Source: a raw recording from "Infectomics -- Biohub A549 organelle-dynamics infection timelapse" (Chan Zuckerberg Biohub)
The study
The archive films live human lung adenocarcinoma cells (A549) carrying fluorescent organelle reporters, in 3D over time on a combined label-free and light-sheet microscope, with and without flavivirus infection. With this marker there are six uninfected fields (well C1) and six Zika fields (well C2); fields of one well may overlap.

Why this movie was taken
It is one field of the Zika set (MOI 5, well C2), not chosen for what it shows and possibly uneventful. Top panel, fluorescence: green is G3BP1, a cytosolic protein that gathers in stress granules; magenta is an mCherry viral infection sensor. From general knowledge, not the record, such sensors are anchored in the endoplasmic reticulum and move into the nucleus once cut by the viral protease. Bottom panel: label-free phase of the same field, one plane. 66 frames, 30 min apart, from 3.5 to 36 h after infection (taking the archive's time as that of the first frame); 0.186 µm per pixel. Frames 44-45 are empty and black. Fluorescence is a projection that may not span the whole cell depth, with gamma 0.7 and fixed contrast; bright parts can saturate. Bleaching, drift and focus are uncorrected.

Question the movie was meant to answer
Do the distributions of G3BP1 and the sensor, and the cells' appearance in phase, change during exposure to Zika virus, and if so when and in which cells?

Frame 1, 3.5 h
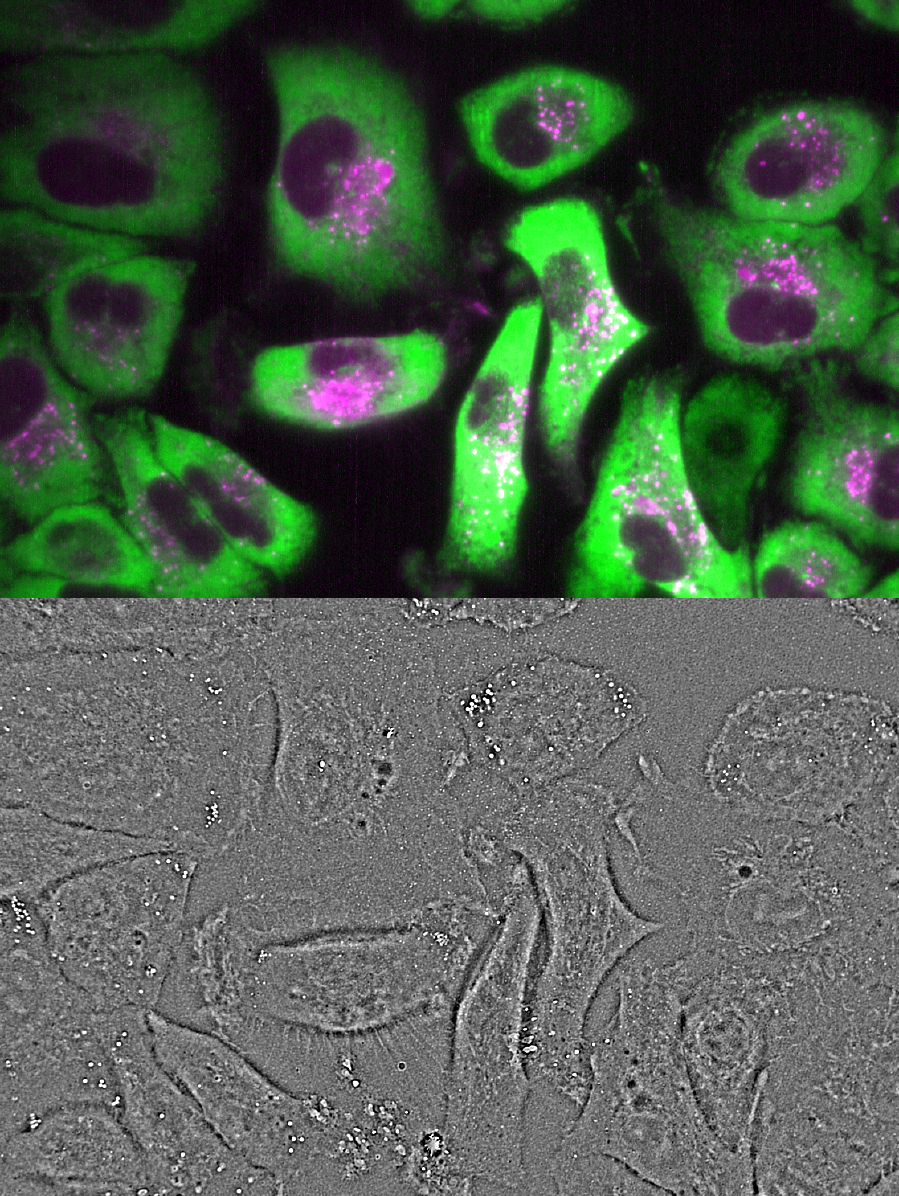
These A549 lung epithelial cells are at an early stage of Zika exposure, and none shows a clear response yet. Flaviviruses enter by endocytosis and translate their genome at the ER into one polyprotein, which the viral protease helps cut. The sensor should report that protease by moving its mCherry into the nucleus. G3BP1 reports the host side: it is normally dispersed in the cytosol, but when translation stalls it can condense with released mRNA into stress granules. In other work Zika often suppresses these granules and uses G3BP1 for its own replication, so infection need not produce them.

At 3.5 h G3BP1 fills the cytoplasm smoothly and is largely excluded from nuclei, as expected of cells still translating. Its level varies widely between cells, probably from unequal reporter expression. Nuclei hold little sensor, so there is no sign of cleavage. Most sensor sits in perinuclear puncta rather than an even ER network; these are probably lysosomes or other vesicles, where mCherry resists degradation. The pale spots in the brightest cells overlap such puncta and could include signal mixing, so they are not good evidence of stress granules. In phase, the cells are spread and attached, with retraction fibres beside one elongated cell and no widespread rounding.

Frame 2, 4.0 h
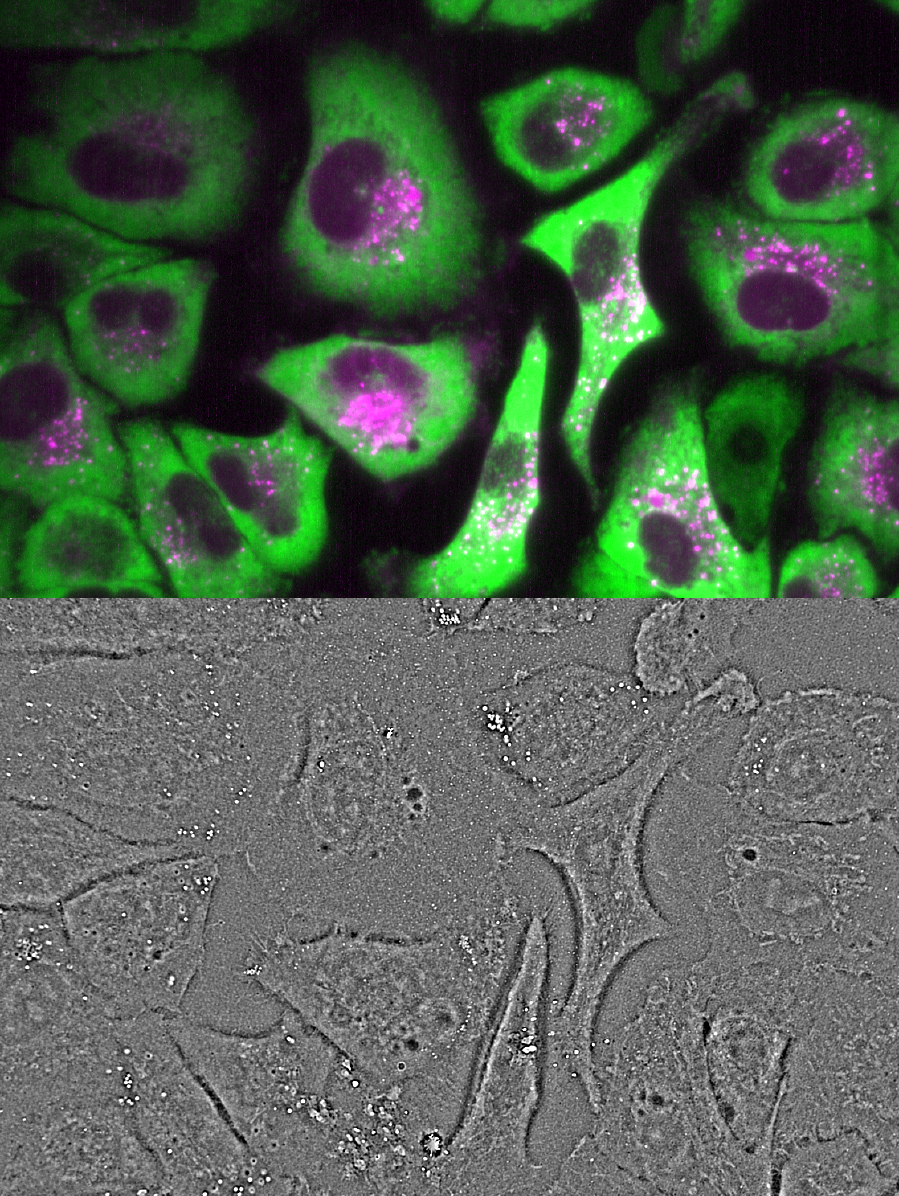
The cells are migrating and reshaping, with no sign yet of a viral response. The two cells brightest in G3BP1, touching at 3.5 h, have separated. The upper one has sent a long process about 25 µm into open space, ending in a ruffled tip in phase. The lower one has narrowed toward its former neighbour, while its nucleus and broad end moved the opposite way. Actin-driven protrusion at one end and contraction at the other probably drive this. Contact inhibition of locomotion could explain the parting, but one interval cannot show it. The cell that had retraction fibres has changed from a compact bar to a triangle, consistent with respreading after its earlier retraction.

G3BP1 stays smoothly cytosolic in most cells, and nuclei have not gained sensor, so neither stress granule assembly nor protease cleavage is evident. The pale spots in the bright cells persist alongside the sensor puncta, still fitting vesicles or signal mixing better than new granules.

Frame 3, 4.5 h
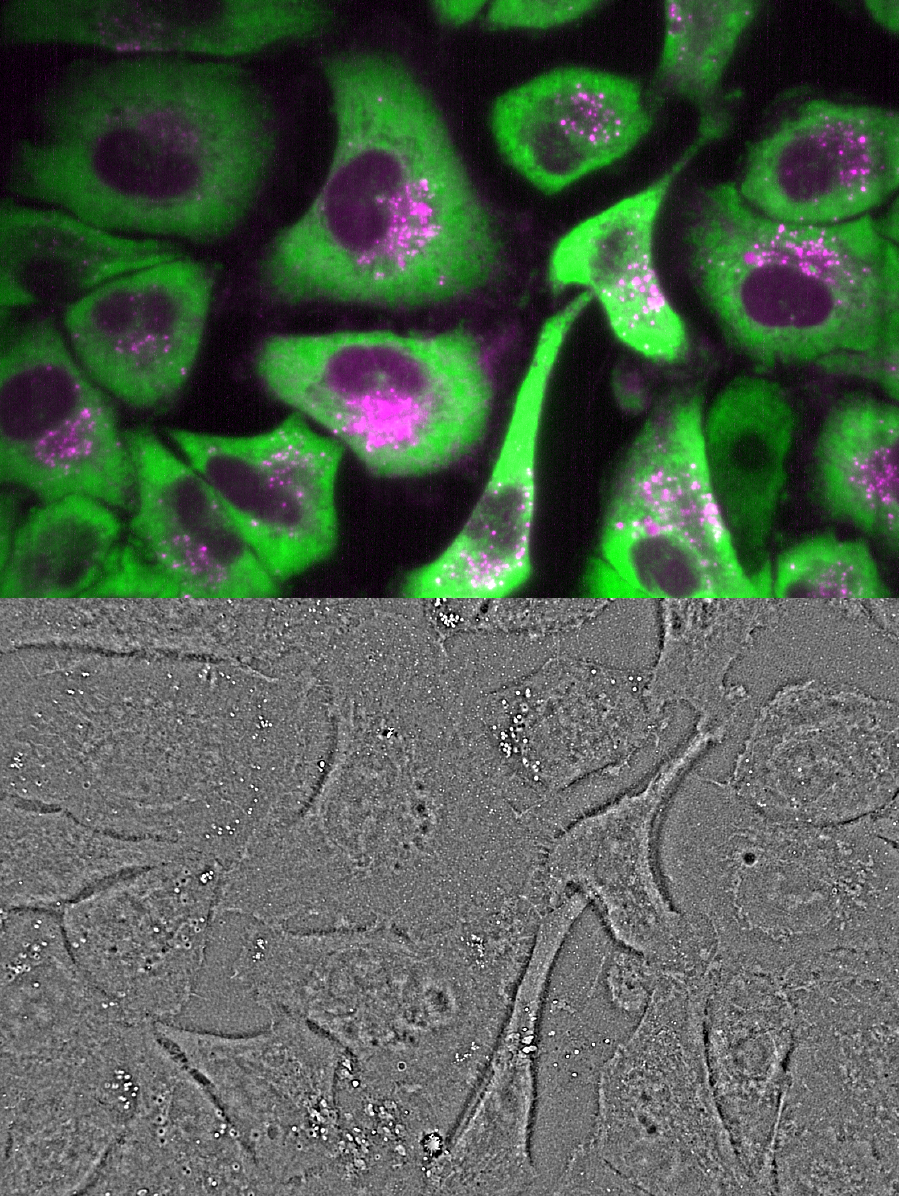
The two cells brightest in G3BP1 are still driven by motility, and they are back in contact. The upper cell has pulled in its long trailing tail by about 20 µm, leaving a blunt, rounded rear. This fits adhesions releasing under actomyosin tension. Its leading process has thinned to a strand, still visible in phase, where it meets a neighbour that has spread toward it. The lower cell has extended a slender process to the upper cell's flank while its nucleus shifted farther the other way, so it is stretching rather than moving as a unit. This renewed contact weakens contact inhibition as an explanation for their earlier parting.

G3BP1 over the upper cell's nucleus looks less excluded, probably because the contracting cell is thicker and cytosol overlaps the nucleus in projection. Elsewhere G3BP1 remains smoothly cytosolic, the sensor puncta stay perinuclear, and nuclei show no clear sensor gain. Neither stress granule assembly nor viral protease activity is evident.

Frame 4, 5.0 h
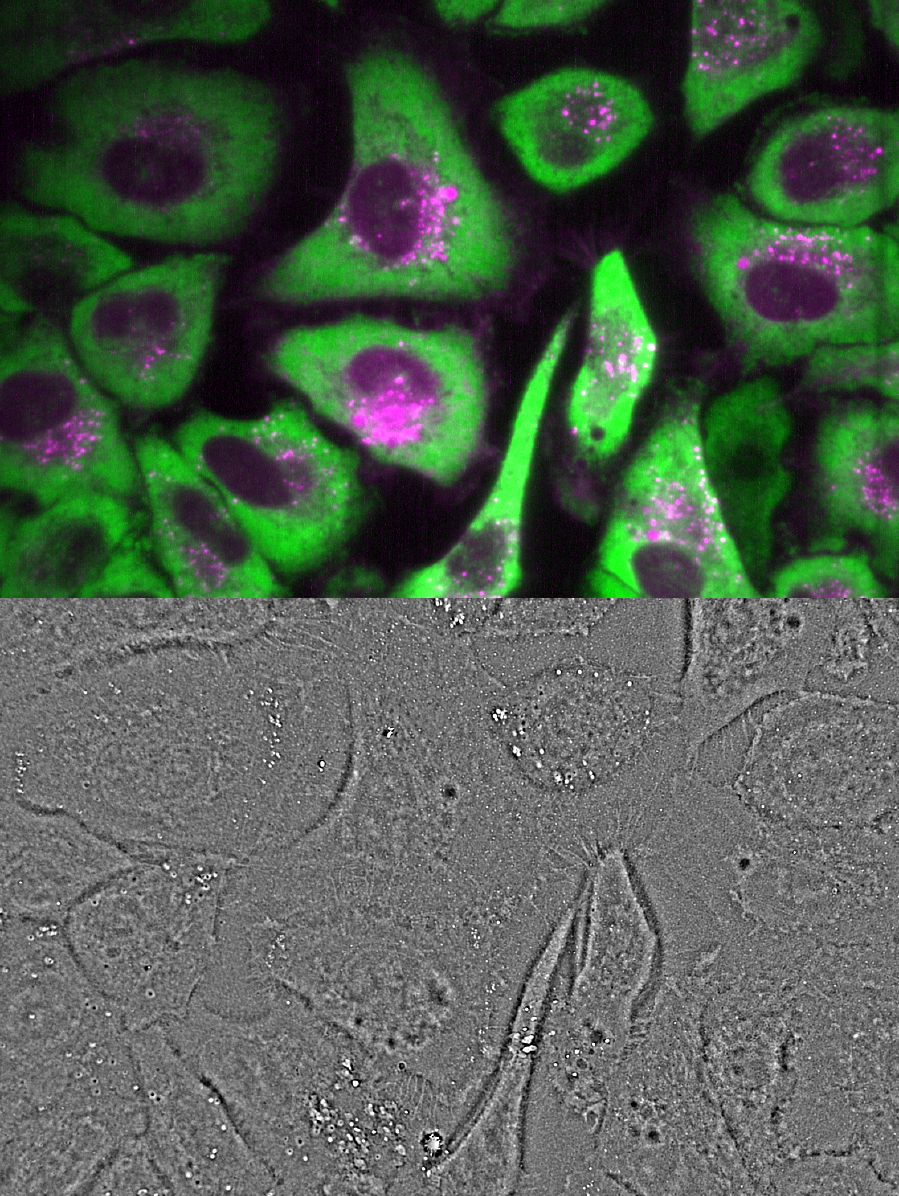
The brightest upper cell has reversed. It has let go of the neighbour it reached at 4.5 h and withdrawn its process by nearly 30 µm, leaving retraction fibres fanning from a now tapered end. Meanwhile its former rear has advanced by about 20 µm, so its polarity was short-lived. Adhesion release and actomyosin contraction probably drive the withdrawal. The neighbour has also shifted away, so either cell may have broken the contact. The lower bright cell stays stretched, its thinning process now alongside the upper cell.

The advancing end holds a round void without G3BP1 or sensor that is dark in phase, probably a fluid-filled vacuole such as a macropinosome. In two other cells, similar phase-dark bodies coincide with large sensor puncta. This strengthens the reading of those puncta as enlarged endolysosomes. Nuclei still gain no clear sensor and G3BP1 stays diffuse, so nothing here points to viral protease activity or stress granules.

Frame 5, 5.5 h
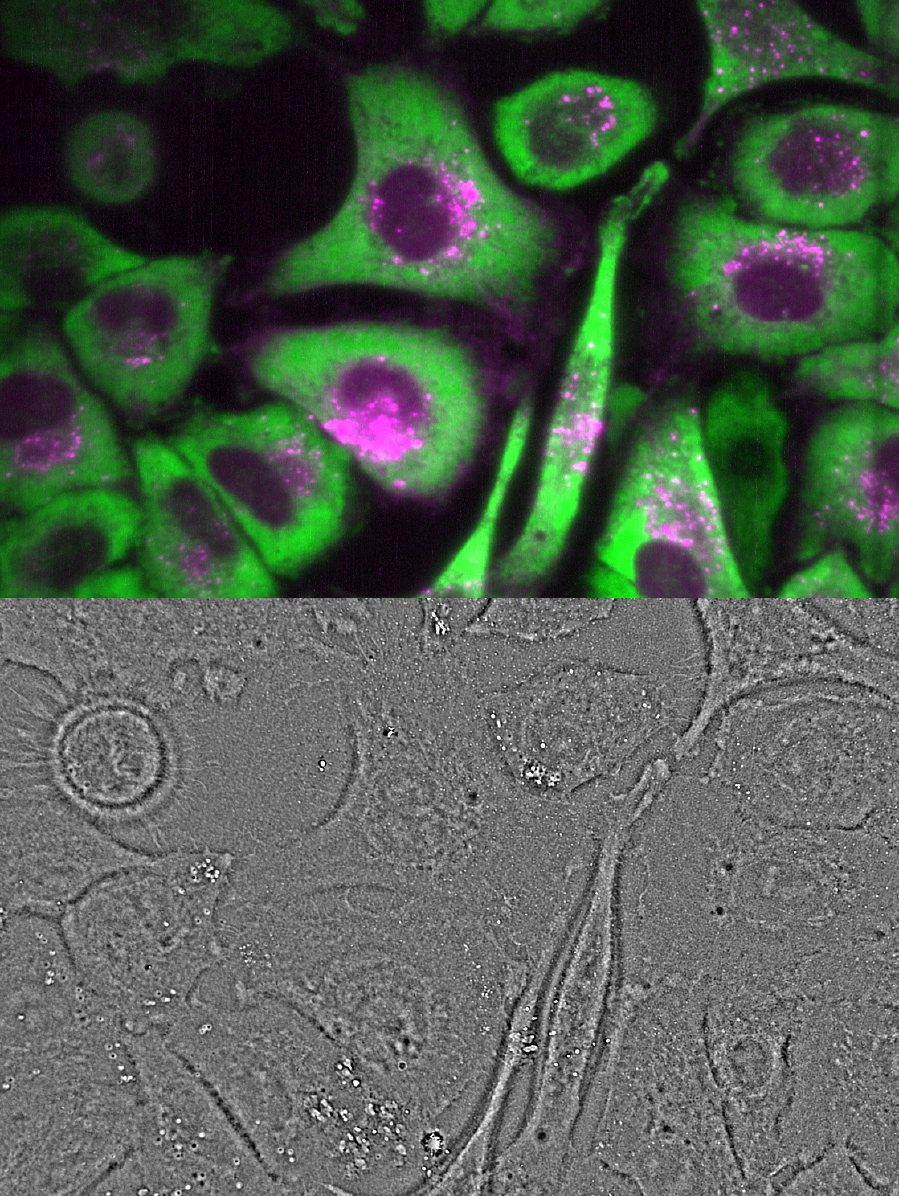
A large, flat cell has rounded up within 30 minutes, most likely to enter mitosis. It was about 40 µm across; it is now a smooth sphere of about 17 µm in phase, with retraction fibres still anchoring it to its old footprint. Cortical actomyosin tension and osmotic swelling normally drive this rounding. The G3BP1-free nucleus is no longer visible, which fits nuclear envelope breakdown, and phase shows coarse internal structure that may be condensed chromosomes. Without blebbing, death is less likely, though not excluded. Its dim fluorescence probably means the taller cell extends beyond the projected depth. Mitosis also mixes nucleus and cytoplasm, so sensor in this cell cannot report protease cleavage.

The upper bright cell has stretched at both ends, sending a ruffled tip to meet a process from another neighbour. Its vacuole has travelled about 22 µm with the opposite end. The lower bright cell has retracted its process. Interphase nuclei gain no clear sensor, and G3BP1 remains diffuse.

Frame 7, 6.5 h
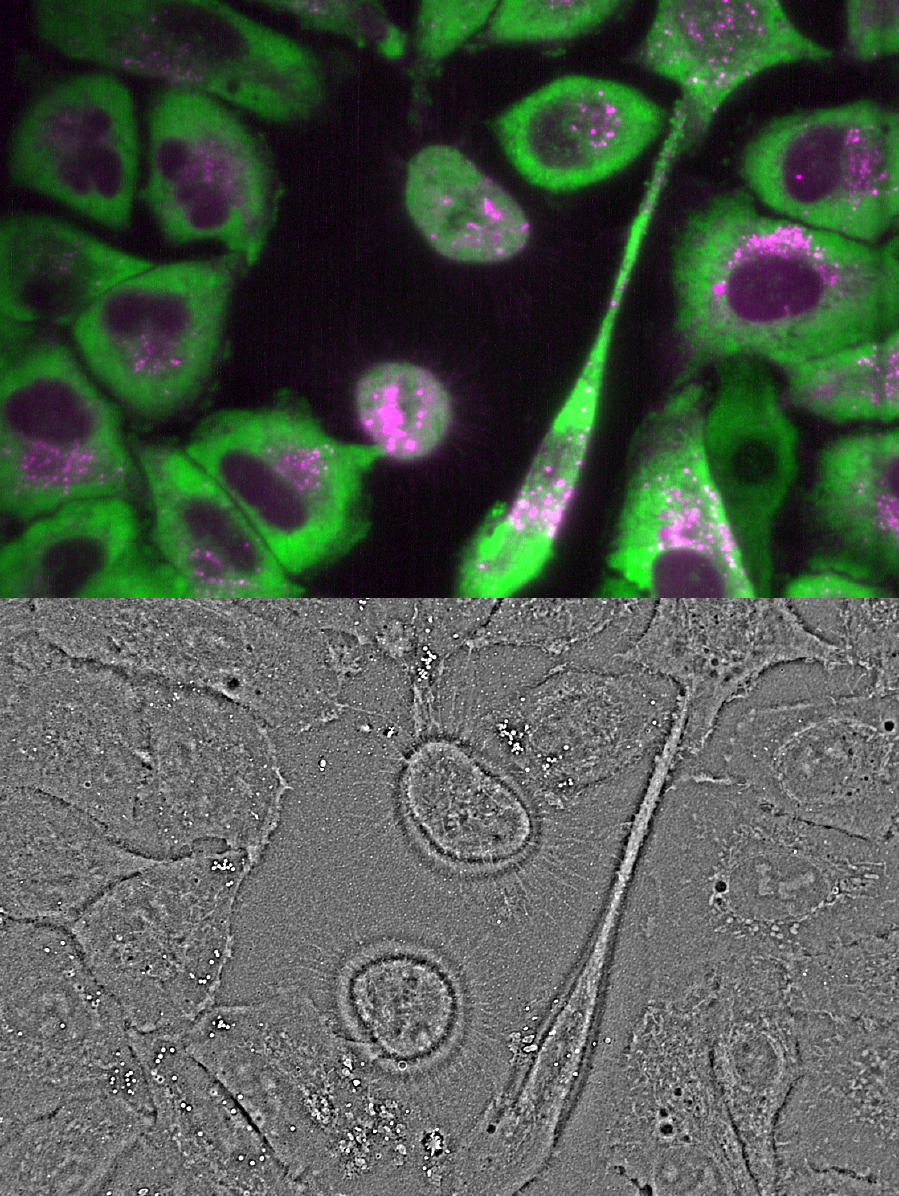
The cell that rounded at 5.5 h has divided, confirming mitosis rather than death. Two daughters lay side by side by 6.0 h and have now flattened. Both again exclude G3BP1 from lobed nuclei, so their envelopes have re-formed, probably still irregular in early G1. Their brighter fluorescence supports the idea that the rounded parent rose partly out of the projected depth.

Two larger central cells have now rounded, most likely also into mitosis. At 6.0 h the upper one was still spread, but its nucleus carried a sensor-lined indentation, perhaps the envelope folding inward in prophase. Now each has a smooth outline and retraction fibres, G3BP1 fills the former nuclear region, and irregular G3BP1-poor patches may be chromosomes. The mixing reflects lost nuclear boundaries, not protease cleavage.

The upper bright cell's body has pulled away from its neighbour, drawing their contact into a thin tether. Interphase nuclei still gain no clear sensor, and no stress granules are evident.

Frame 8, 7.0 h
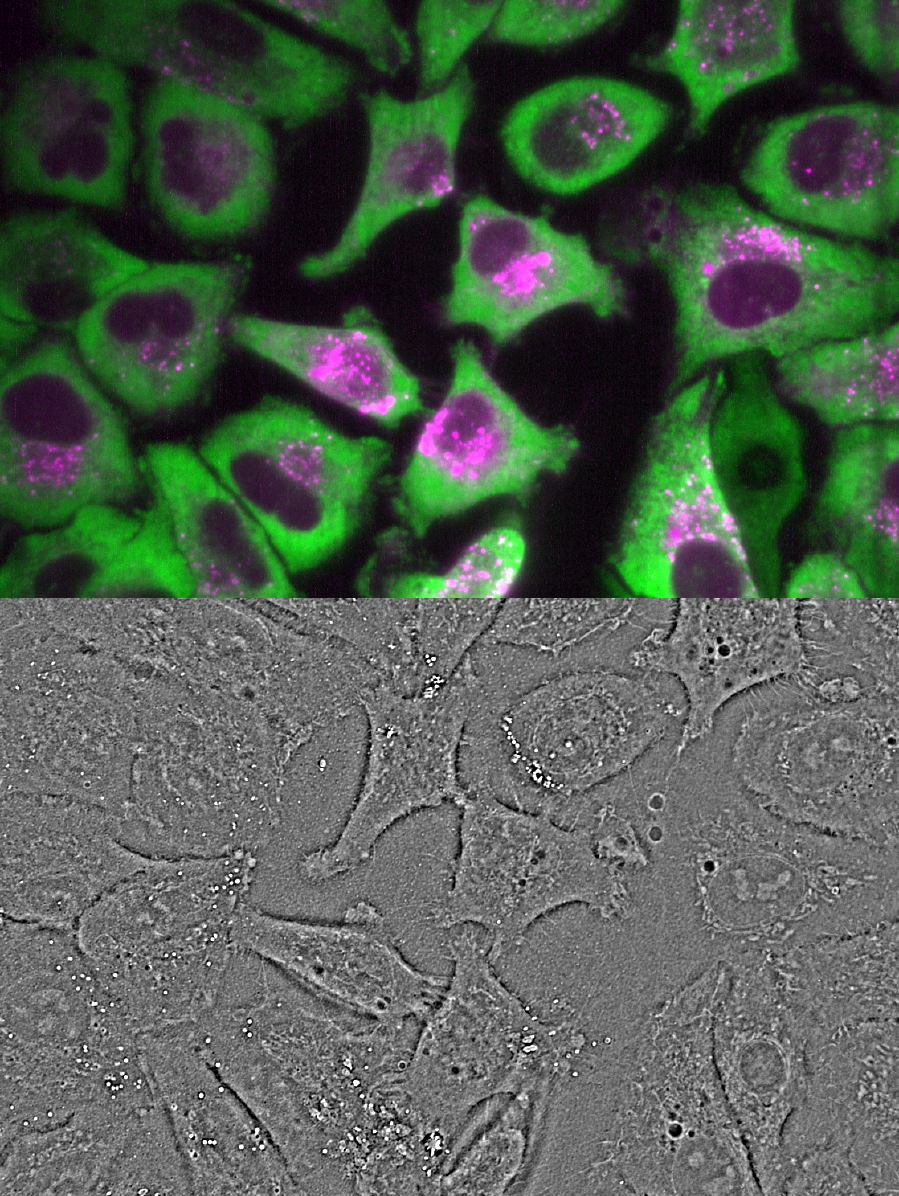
Both central rounded cells have divided and respread within this interval, confirming mitosis. Each has left two daughters, now flat and angular in phase with ruffled tips, as renewed adhesion and actin protrusion would produce. The daughters of each pair still touch, so their final separation is not shown. G3BP1 is excluded from nuclei again, so their envelopes have re-formed. Sensor puncta pass to all four daughters but unequally in the upper pair: one has a large cluster beside its nucleus, its sister only a few. This fits vesicles being inherited whole and partly by chance. Haze and puncta over some daughter nuclei probably lie above or below them, so they are weak evidence of protease cleavage.

The brightest cell has lost its tether of about 75 µm, its body drawn back to the field edge and the former neighbour left with a short, pointed tail. Detachment or breakage under tension could explain this. G3BP1 stays diffuse, and three mitoses within about two hours show that cell-cycle progression continues under Zika exposure.

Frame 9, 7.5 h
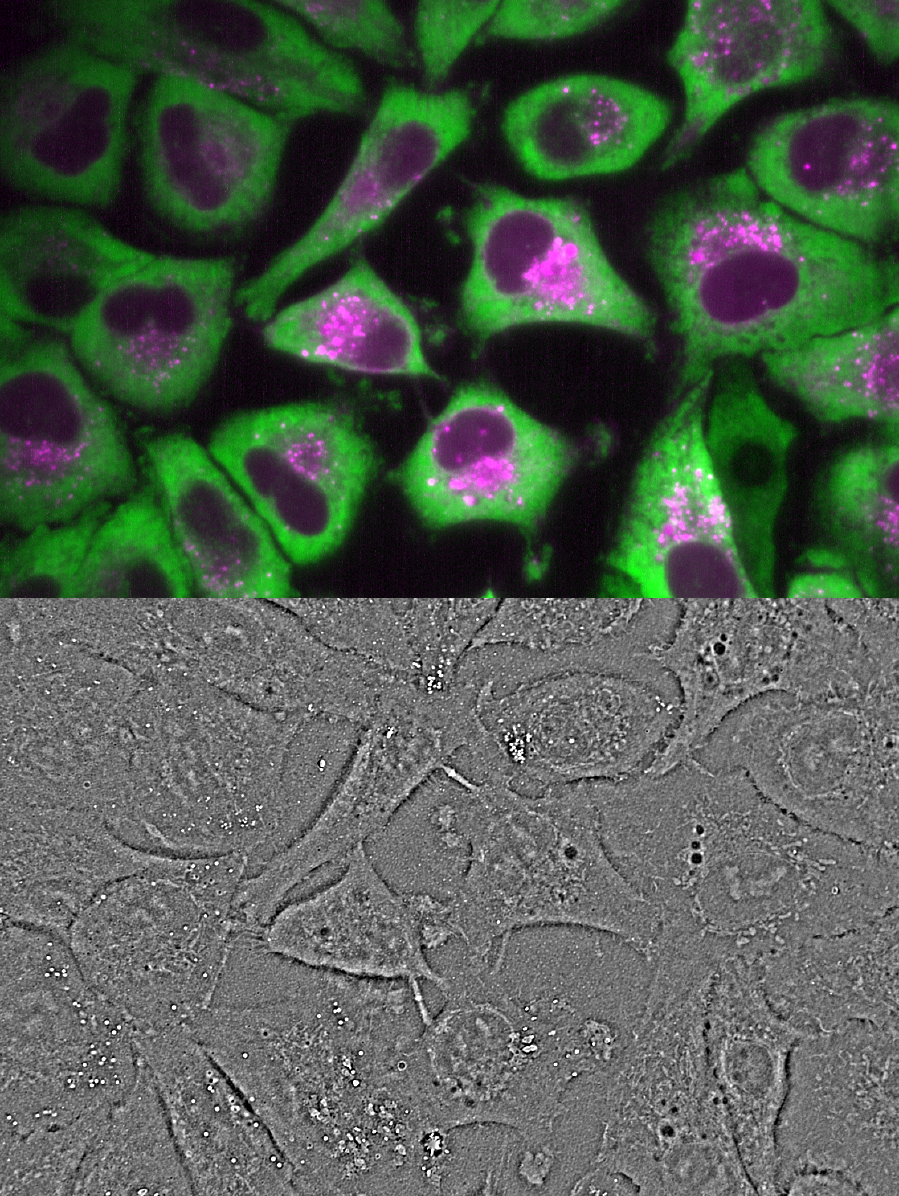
The daughters of the two central divisions are still joined in pairs, so cytokinesis is not yet finished. Phase now shows a straight, bright rod between each pair of sisters, and a faint strand also appears in fluorescence between the lower pair. These are probably intercellular bridges, which commonly persist after furrowing until ESCRT-III cuts them, although ordinary tethers cannot be excluded.

The daughters are continuing into G1. Their nuclei have become smoother and more sharply free of G3BP1, and the rounder two have enlarged, as expected with chromatin decondensation and nuclear import. Sensor puncta have gathered beside the nucleus, probably through dynein transport toward the centrosome. Their departure from over the lower pair's nuclei supports overlap rather than protease cleavage. Some ruffled tips remain as G3BP1-containing islands, either shed cytoplasm or ends of very thin processes.

The brightest cell has almost left the field. Elsewhere G3BP1 stays diffuse, and nuclei gain no clear sensor.

